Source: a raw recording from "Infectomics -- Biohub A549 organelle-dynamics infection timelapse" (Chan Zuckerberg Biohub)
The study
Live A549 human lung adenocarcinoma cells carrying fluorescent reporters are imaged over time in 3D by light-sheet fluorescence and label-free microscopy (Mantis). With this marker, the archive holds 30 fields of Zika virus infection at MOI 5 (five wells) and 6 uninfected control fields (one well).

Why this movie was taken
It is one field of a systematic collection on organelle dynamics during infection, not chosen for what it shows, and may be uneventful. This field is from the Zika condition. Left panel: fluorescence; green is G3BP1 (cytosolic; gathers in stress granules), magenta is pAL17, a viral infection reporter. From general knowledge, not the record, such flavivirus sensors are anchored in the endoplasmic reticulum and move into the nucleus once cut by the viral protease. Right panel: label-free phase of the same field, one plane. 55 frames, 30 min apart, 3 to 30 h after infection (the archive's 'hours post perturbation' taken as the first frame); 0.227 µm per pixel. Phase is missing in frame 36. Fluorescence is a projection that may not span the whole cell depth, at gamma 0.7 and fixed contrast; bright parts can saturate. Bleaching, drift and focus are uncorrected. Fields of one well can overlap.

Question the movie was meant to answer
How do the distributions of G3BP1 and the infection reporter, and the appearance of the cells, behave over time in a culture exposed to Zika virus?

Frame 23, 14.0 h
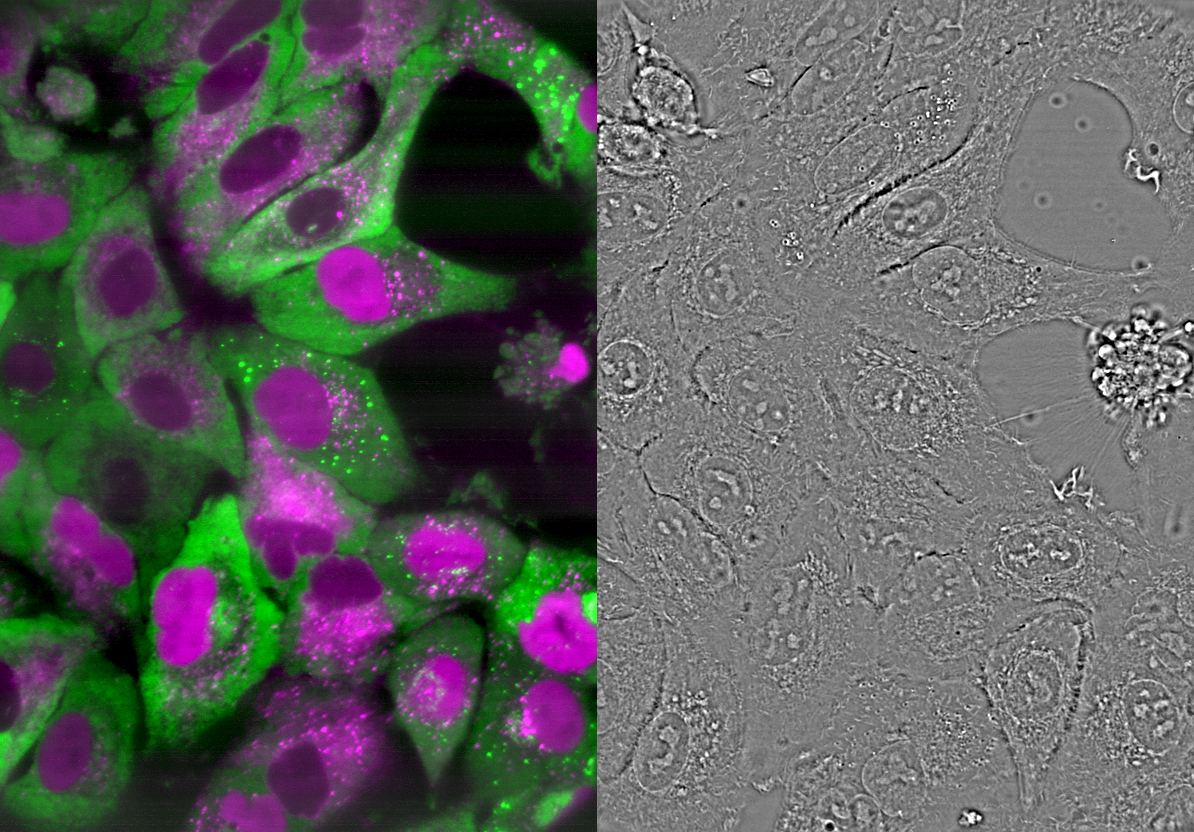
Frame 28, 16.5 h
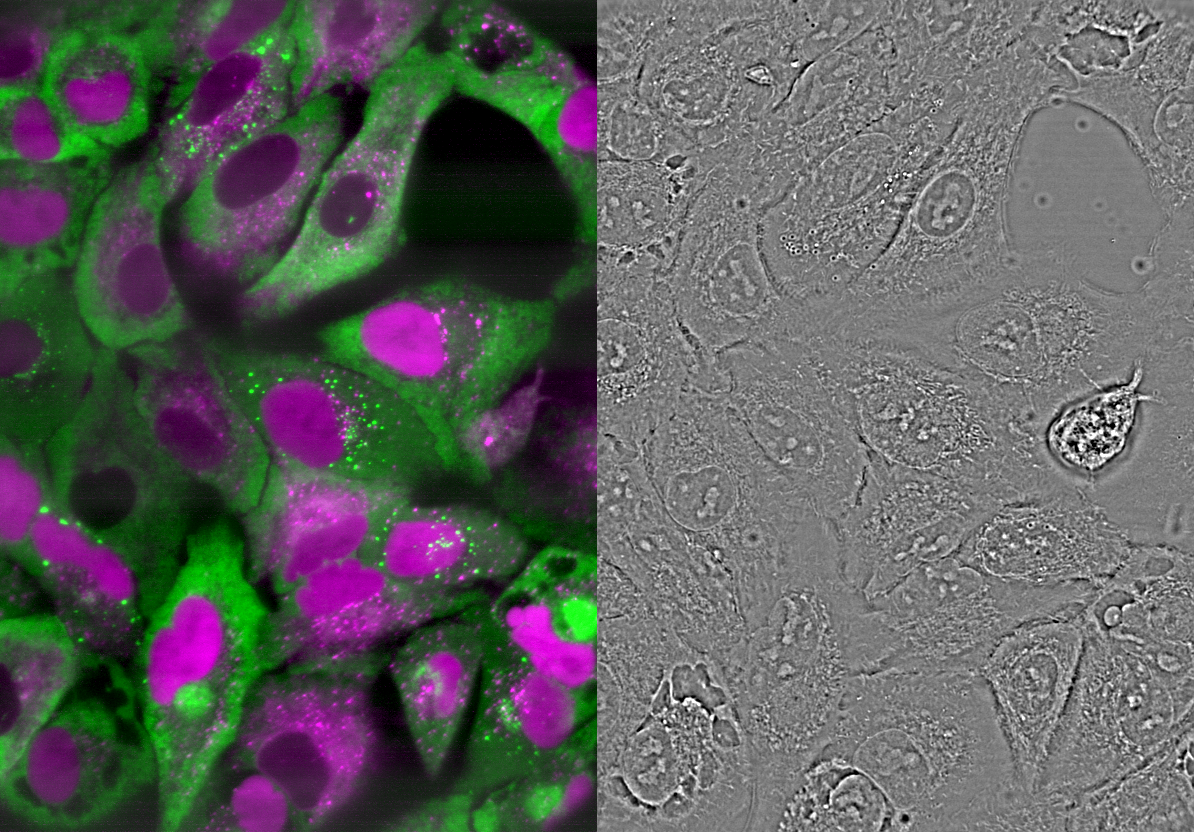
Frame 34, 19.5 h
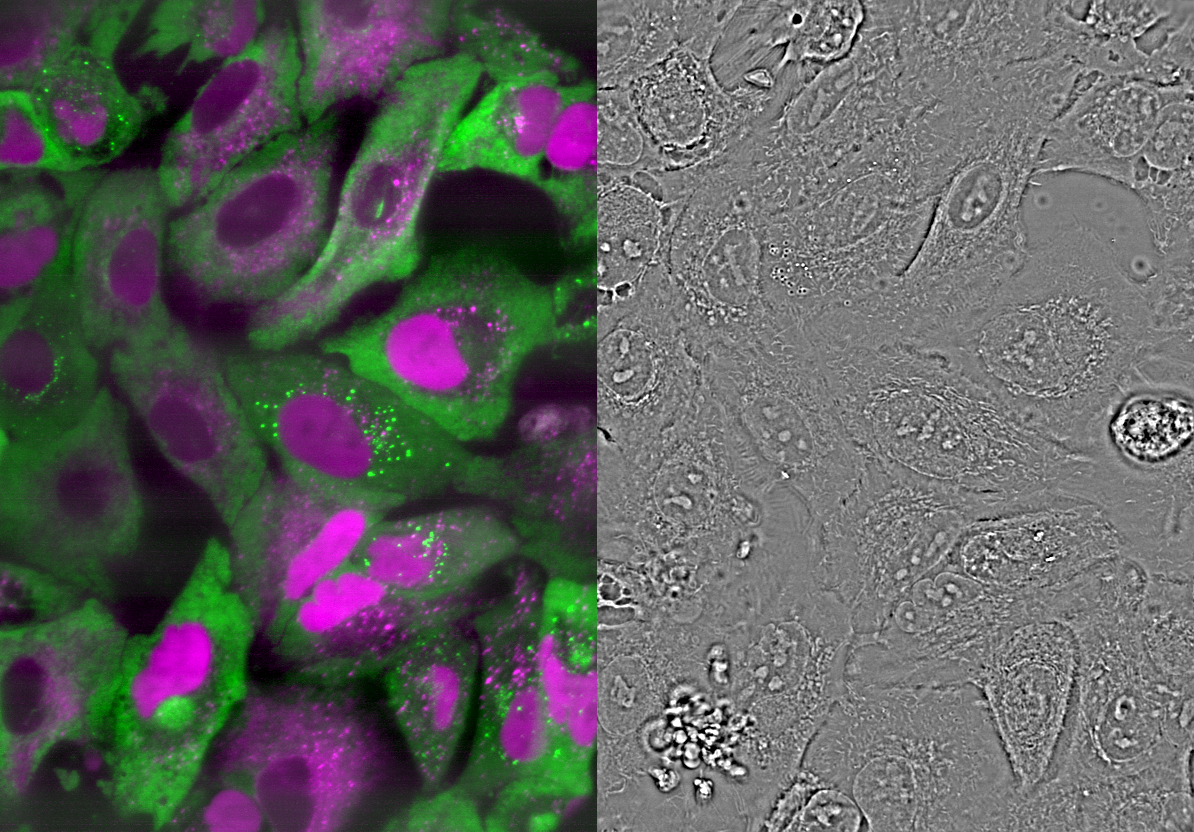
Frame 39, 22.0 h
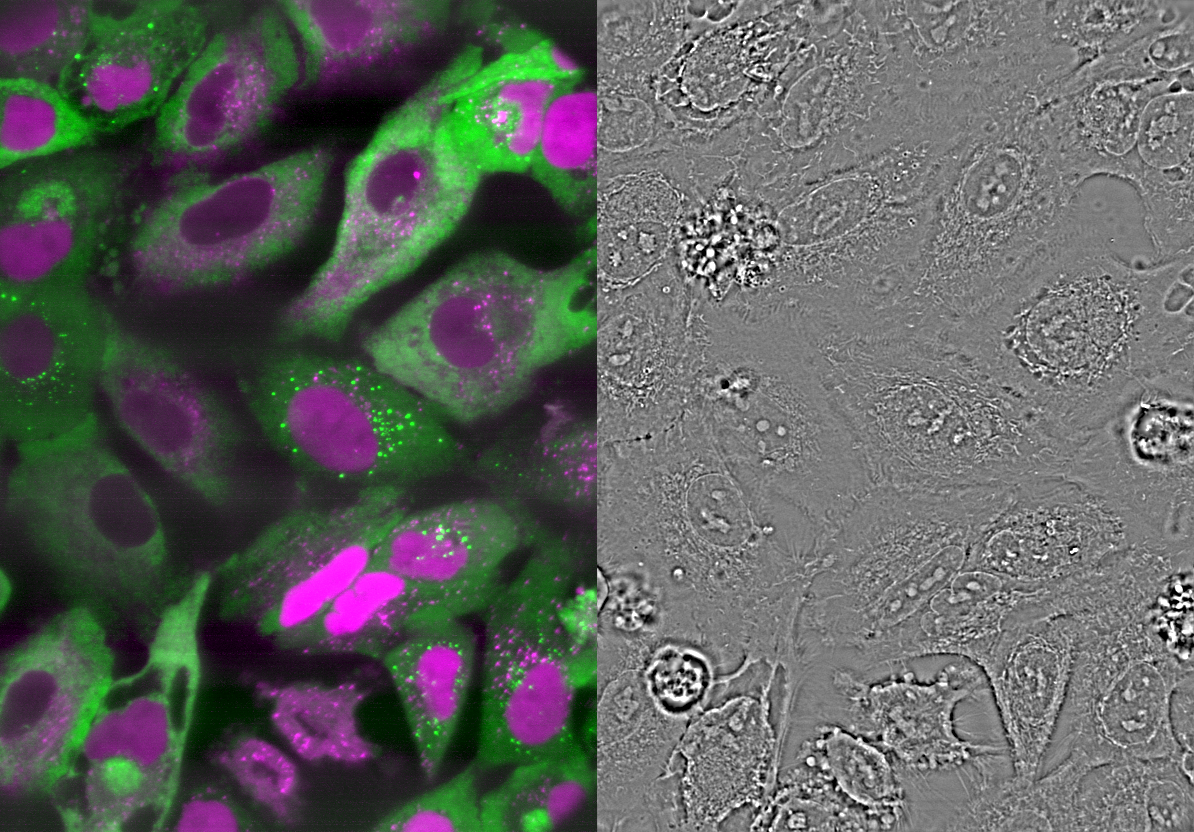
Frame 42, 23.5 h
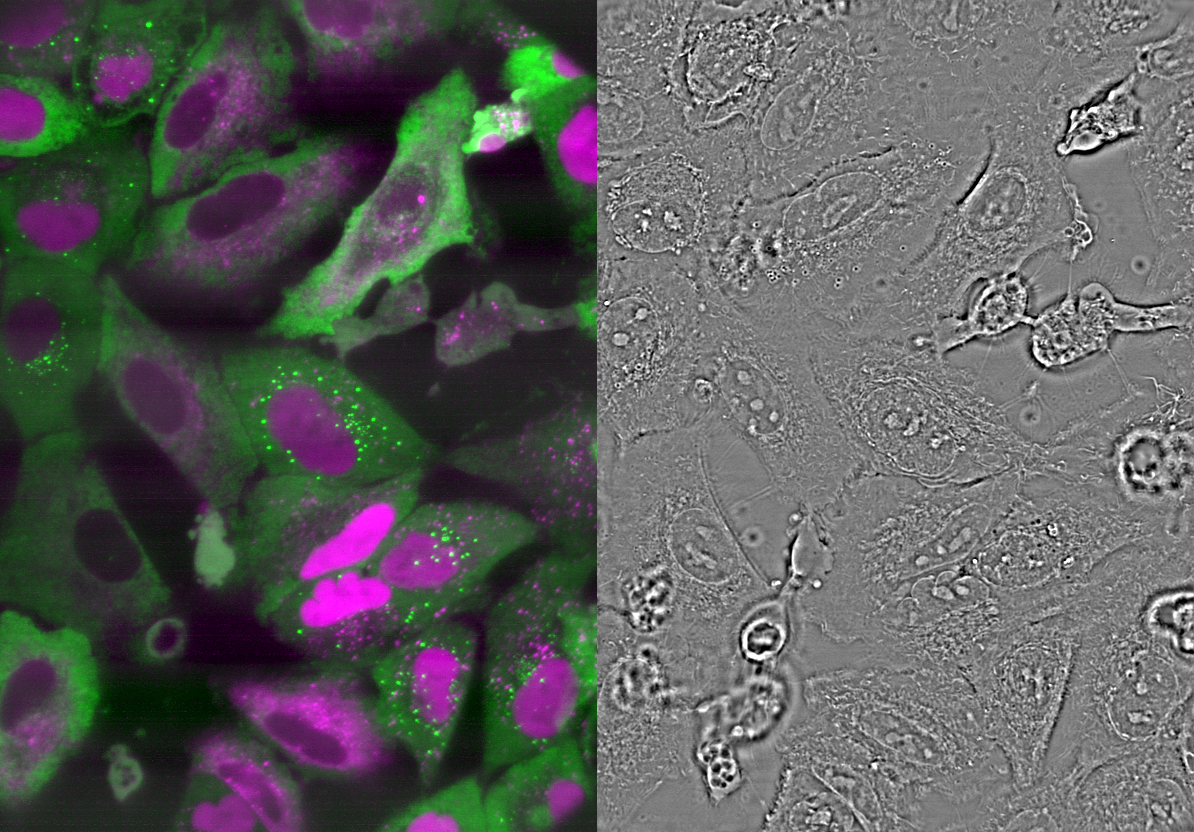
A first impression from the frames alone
Vacuoles collapse as G3BP1 condenses, within about one frame. Seen in the frames: the lower-left cell loses its large vacuoles at about 17-17.5 h as puncta appear, and the upper-left cell shows a ring of peripheral vacuoles at 19 h replaced by puncta at 19.5 h. Established: G3BP1 condensation depends on free RNA and on cytoplasmic concentration and crowding. Inference: fluid or ion release from vacuoles, or loss of cell volume when they empty outside, might itself change crowding and favour condensation; a common stress could drive both. Their fates diverge, because the lower-left cell blebs by 19 h whereas the upper-left cell persists.

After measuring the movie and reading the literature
Granules do not wait for vacuoles to collapse
In a few Zika-exposed lung cells picked by eye, G3BP1 granules were already present while large vacuoles were still open, and in one cell the vacuoles refilled without granules forming at the time, so collapse is not needed for granules, though half-hourly images cannot settle cause.

No cause was tested here: that would need minute-scale imaging, a fluid dye, cell volume and a perturbation. What follows concerns order, in cells chosen by eye.

Two Zika-exposed cells were said to lose their vacuoles just as G3BP1 condensed. Vacuoles and granules are present in both, but the order is not as claimed. In the lower-left cell, vacuoles open at 16.0 h and are largest at 17.0 h, where phase outlines them clearly. Granules appear in that frame, with puncta rising from 7 to 37. The vacuoles are gone by 18.0 h, and granules persist until the cell blebs (strong count 20 at 18.5 h). In the upper-left cell, granules appear between 19.0 and 19.5 h while the ring fades in green, but phase gaps remain around the nucleus. Its diffuse signal falls too. This case stays ambiguous.

Across five Zika fields I examined nine cells with both features. In five, granules appear beside open vacuoles; in one they precede vacuoles; three are ambiguous and could fit the original idea; in none do granules clearly follow collapse. Two cells refilled completely before any blebbing. In one, granules came first. In the other, in well C5, strong puncta stayed at 0-2 from 16.5 to 19.5 h, through and after refilling, and reached 6 only at 20.0 h. Five vacuolated cells formed no obvious granules, some dying early, and four granule-bearing cells showed no vacuoles. One control field lacked clear granules, although one cell there has dark perinuclear holes.

My reading is that vacuolation and condensation are separate, overlapping late outputs of infection, at about 60 %. A shared stress programme is inferred; PKR-dependent eIF2alpha phosphorylation in Zika infection is reported (abstract). The nearest paper opened, PMC10830107, reports stress granules in response to Zika. What is left is only their order relative to vacuoles in a few cells.

Growth of vacuoles might concentrate the cytosol. Diffuse signal rose before granules in two of five cells and did not in three, so this is open but weak.

The display could mislead: a depth-limited projection, one phase plane and 30-minute sampling can hide vacuoles, reveal puncta or miss a fast collapse. Phase and fluorescence agree in the two cells that matter most, the lower-left and the refilling C5 cell. The record has no paper and no such result.

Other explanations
1. Collapse triggers granules (about 8 %). For: 3 of 9 ambiguous cells (main upper-left, 2 to 13 strong puncta at 33-34; C6 bottom, 6 to 31 at 36-37 as the dark space turns hazy; B5 A, vacuoles at 25-26 less distinct at 27 as puncta appear). Against: 6 of 9 cells have puncta before or without collapse; 1 of 2 complete refills had no puncta at the time. Faster, smaller collapses between frames would be missed.

2. Vacuole GROWTH concentrates the cytosol and favours granules (about 15 %). For: onset with vacuoles growing or open in 5 of 9; green p90 rises before onset in C5 left-upper (105 to 146, frames 20-25) and B6 middle (113 to 153, frames 30-37) (27, 35). Against: no prior rise in main lower-left (60-67, frames 26-29), C6 top right (73 to 59, frames 33-35) or main upper-left (122 to 87, frames 31-33); 5 vacuolated cells without obvious granules; 4 granule cells without visible vacuoles; C6 top-right granules fade as vacuoles grow. Intensity in a projection is not concentration, and volume is unmeasured.

3. Coincidence of independently timed events, both common at about 16-22 h (about 12 %). No timing statistics were run, so it cannot be separated well from the best explanation.

4. Optical (about 5 % as the whole story). A projection or plane shift as cells round or flatten could hide vacuoles or reveal puncta. It is a serious concern for the upper-left cell, whose green falls about a fifth in one step, and for C5 left-upper, whose p90 falls 146 to 95 at onset. It fits the lower-left and C5 left-lower cells poorly, because single-plane phase agrees with fluorescence there.

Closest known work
NEAREST OPENED: PMC10830107 (opened at passages only): stress granules assembled in response to Zika or West Nile infection and G3BP1-dependent condensation of viral RNA. Same protein and virus; no vacuole passage returned. Left as new here: only the order of granules and vacuoles within a few live cells, a small descriptive addition.

PMC6613768 (opened at passages only): Zika alters stress-granule protein distribution and disrupts arsenite-induced granules, by immunofluorescence; the keyword 'vacuol' returned no passage.

Abstracts only, not opened: PMC10653888, PKR-dependent eIF2alpha phosphorylation in dengue and Zika infection peaking at 24 h; PMC5225315, flavivirus translation repression uncoupled from stress responses; PMC7697661, numerous vacuoles in Zika-infected neural progenitors; PMC7508361, caspase-independent effect in myoblasts; PMC7948973, hyperosmotic crowding drives condensates, relevant to rival 2.

Recalled, not found or opened: Monel et al. 2017, Zika-induced vacuoles and paraptosis-like death. A lead only.

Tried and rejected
Collapse as a necessary trigger: rejected for 6 of 9 cells, not for the 3 ambiguous ones. Saturation, bleaching and whole-frame focus as causes: not supported (3, 27). Projection effects: not excluded in cells without a phase check; phase was viewed for 4 cells (main lower-left, main upper-left, C5 left-lower, C6 bottom; 10, 11, 29, 30), and C5 left-upper appears in a check.

Whole-field spot counts (28): Zika fields rise from 39-58 at frame 1 to peaks of 239-398; the control ranges 35-129, so the detector has a background from texture and debris and these counts are coarse support only.

Other measurements against or unclear: lower-left strong puncta rise again to 20 at frame 32; C6 bottom has a transient 19 strong spots at frame 32 from clumpy texture; C6 top-middle's box gives 5-6 strong spots at frames 30-33, so 'no granules' is by eye; one main daughter shows fine perinuclear speckle at 47-48 (25); the control has one cell with dark perinuclear holes (19). B5 boxes overlap. Fixed boxes include neighbours. Cells were picked by eye; three control fields were not opened.

